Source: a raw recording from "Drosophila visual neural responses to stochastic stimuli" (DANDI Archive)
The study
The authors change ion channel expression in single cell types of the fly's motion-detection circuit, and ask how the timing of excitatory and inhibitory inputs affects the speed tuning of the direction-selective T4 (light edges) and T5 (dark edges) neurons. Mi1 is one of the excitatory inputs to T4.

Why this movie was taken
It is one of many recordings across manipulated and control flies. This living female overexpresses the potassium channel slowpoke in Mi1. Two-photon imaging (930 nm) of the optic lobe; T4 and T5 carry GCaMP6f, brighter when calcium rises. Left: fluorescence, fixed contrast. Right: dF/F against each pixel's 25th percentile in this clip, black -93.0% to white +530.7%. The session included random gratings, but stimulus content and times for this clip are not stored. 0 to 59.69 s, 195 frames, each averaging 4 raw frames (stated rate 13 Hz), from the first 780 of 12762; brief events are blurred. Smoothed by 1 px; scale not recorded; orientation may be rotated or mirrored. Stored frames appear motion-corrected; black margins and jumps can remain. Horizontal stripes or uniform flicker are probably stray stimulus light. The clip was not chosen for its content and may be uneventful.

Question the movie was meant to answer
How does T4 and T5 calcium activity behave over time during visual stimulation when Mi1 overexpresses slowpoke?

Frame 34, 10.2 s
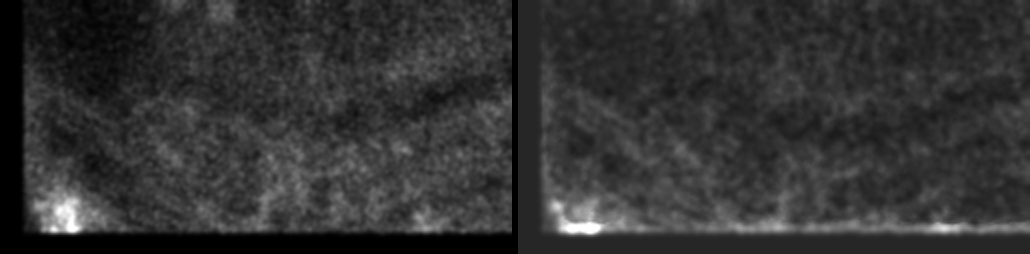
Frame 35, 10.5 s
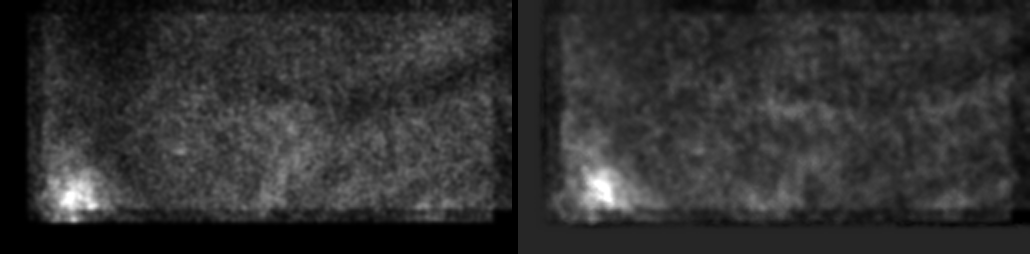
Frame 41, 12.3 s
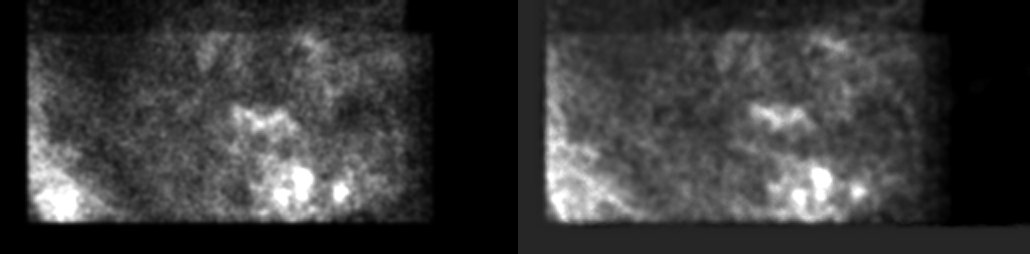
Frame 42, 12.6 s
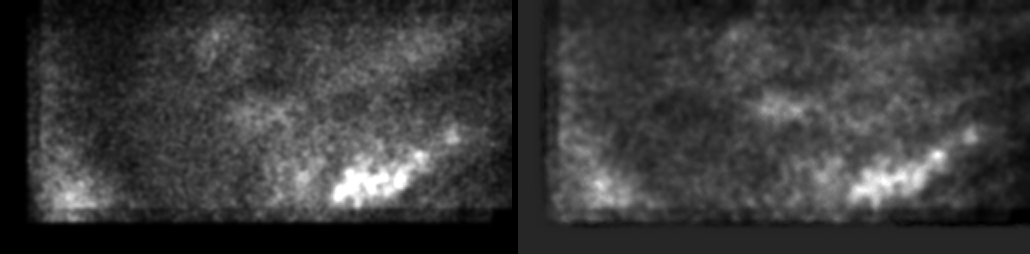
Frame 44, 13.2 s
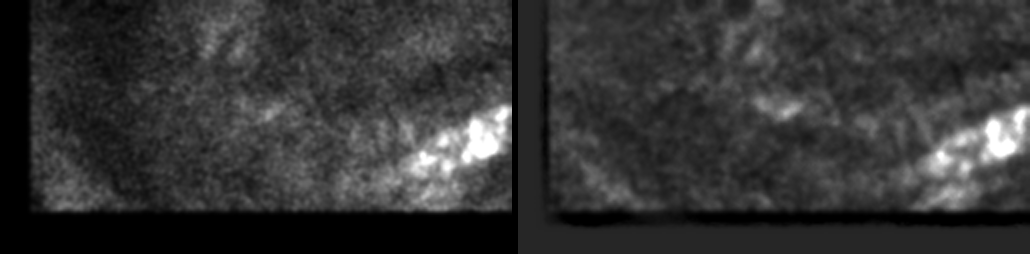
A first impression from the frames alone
Corner response alternates strong-weak-strong-weak-strong while sweep direction changes only every second bout. Seen: the corner is strong near 10-12 s, weak near 24 s, strong at 34.5-35.1 s, weak at 47 s and strong again from 58.8 s. Sweeps run outward, outward, inward, inward. The fifth bout extends the alternation, so two features vary with different periods, about 24 s and probably about 47 s. Inference: the bouts could be a crossed design, for example two contrast polarities by two directions, with the corner reporting one factor such as polarity. If so, the corner might hold dendrites of only T4 or only T5, and the two types could be told apart functionally despite the shared GCaMP6f. Only five bouts are available.

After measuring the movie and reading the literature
Corner tissue answers every second sweep, probably brightening
In five of the five flies where this corner tissue is in view, it lights up strongly in the first and third of four visual events and weakly in the second and fourth, perhaps because it holds input branches of cells that respond only to brightening edges, although which events were brightening is not recorded.

The deciding tests could not be run: no stimulus log, no later frames and no anatomical stack were available. Which bouts were light edges, and which neuropil the corner is, are therefore inferred.

T4 dendrites lie in the innermost medulla and T5 dendrites in the lobula, while the axons of both share the lobula plate. A field covering the lobula plate and a corner of one input neuropil should show a main area that answers light and dark edges and a corner that answers one kind.

The pixels fit. In this fly the corner peaks at 2.97, 0.56, 3.04, 0.35 and 1.20 dF/F in five bouts (quiet SD 0.036), the neuropil at 1.26, 0.92, 1.15, 0.70 and 0.22. ROI position does not matter. Activity sweeps outward in bouts 1-2 and inward in bouts 3-4. Four-frame averaging blunts peaks but treats all bouts alike.

The alternation over bouts 1-4 occurs in five of five flies with the tissue in view. One fixed lower-left region, not chosen from each fly's data, gives strong/weak ratios of 4.6, 4.3, 3.4, 18 and 3.3, and 1.5 in the fly whose corner is not framed. Three of the five are controls, so slowpoke in Mi1 is not the cause. The sweep order itself is clear in only four of six flies.

Bout 5 is weaker evidence. It stands out in three of five flies, is marginal in one and fails in one. Its map matches the early event of bout 1 best in five of six flies, so it is probably a repeat beginning about 49 s later. The excerpt thus shows each of four conditions once; a longer alternation is untested.

Polarity rests on background. After strong bouts the picture stays brighter until the next weak one, nearly additively in three flies, as if the screen had been left bright; but the rise is partly proportional in two and absent in one, and a related study filtered stimulus light out. I put T4 dendrites with light edges at about 70%, and T5 dendrites with dark edges at about 15%.

Telling the types apart by place under a shared driver is in print, and sorting ROIs by light and dark edges is a stated procedure. The source paper could not be opened. The observation is real and reproducible, and its likely explanation is ordinary.

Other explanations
1. Corner = T5 dendrites in lobula, strong = dark edges: about 15%. Same alternation with opposite sign; only the raised background speaks against it, moderately.
2. Another alternating factor (speed, contrast, screen order): about 10%. Not excluded without the log; in 4 of 5 flies the neuropil answers both kinds of bout about equally, which makes a large strength difference unlikely.
3. Motion, border or registration: under 3%. Same timing in three flies with no frame shifted over 5 px.
4. Projection, averaging or excerpting: under 3% for the alternation. Each movie frame averages 4 raw frames (0.31 s), which blunts peaks but in all bouts alike, and cannot remove a 2-3 dF/F event lasting about 1 s; contrast is fixed within a movie; the 25th-percentile panel was not used. Excerpting does matter: the 780 of 12762 raw frames cut off bout 5 and leave each condition seen once, so 'alternation' over a longer run is untested.
5. Slowpoke in Mi1: under 2%; also in three controls.
6. Habituation or chance: under 2%; bout 3 is strong again and the phase is the same in five flies.

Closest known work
Nearest opened paper: PMC10673857 (passages): T4 dendrites in medulla and T5 dendrites in lobula imaged from a shared driver line because they can be unambiguously identified there; T4 ROIs preferred ON edges, T5 ROIs OFF edges. Same: separating the types by place and polarity with one indicator. Differs: jRGECO1a and a known stimulus. What is left as new here: no biological principle, only that these raw files contain such a region.
PMC7069908 (passages): review; T4 connects medulla layer 10, and T5 the posterior lobula layer, to the lobula plate; cites Maisak 2013 for T4 = ON edges, T5 = OFF edges.
PMC10522332 (passages): T4/T5 imaging at 930 nm, 6-13 Hz, three screens; ROIs called T4- or T5-dominant by response to light v dark edges; stimulus light filtered out.
PMC8371135 (passages): direction selectivity emerges in dendrites of T4 (ON) and T5 (OFF).
PMC5582866 (abstract only): T4 ON, T5 OFF, four subtypes each.

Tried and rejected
Against the reading: bout 5 fails in rec_15982835 and is within noise in rec_15982796; the main-movie box gives only 1.3 in rec_15982835; sweep order is not clear in rec_15982796 and rec_15982835; weak bouts are not silent in this fly (bout 2, 0.56) or in rec_15983024 (0.69); the neuropil of rec_15983404 also prefers strong bouts (2.4).
Elsewhere: tile maps show scattered strong- or weak-bout preferences outside the corner, so polarity or direction preference is not unique to it. An upper-right layer in this fly responds chiefly in bout 4 (0.95 v 0.15-0.29); not pursued.
Row-noise test for stimulus light: higher in the plateaus in all six flies, barely in rec_15982796 (0.00442 v 0.00435); not decisive, since shot noise also rises with brightness.
A first bout 5 correlation returned NaN and was redone. rec_15982796 registration hit its search limit and its trace has gaps.
Peaks are maxima over windows of unequal length (2.7-5.5 s); subtracting the pre-bout level does not change the order.

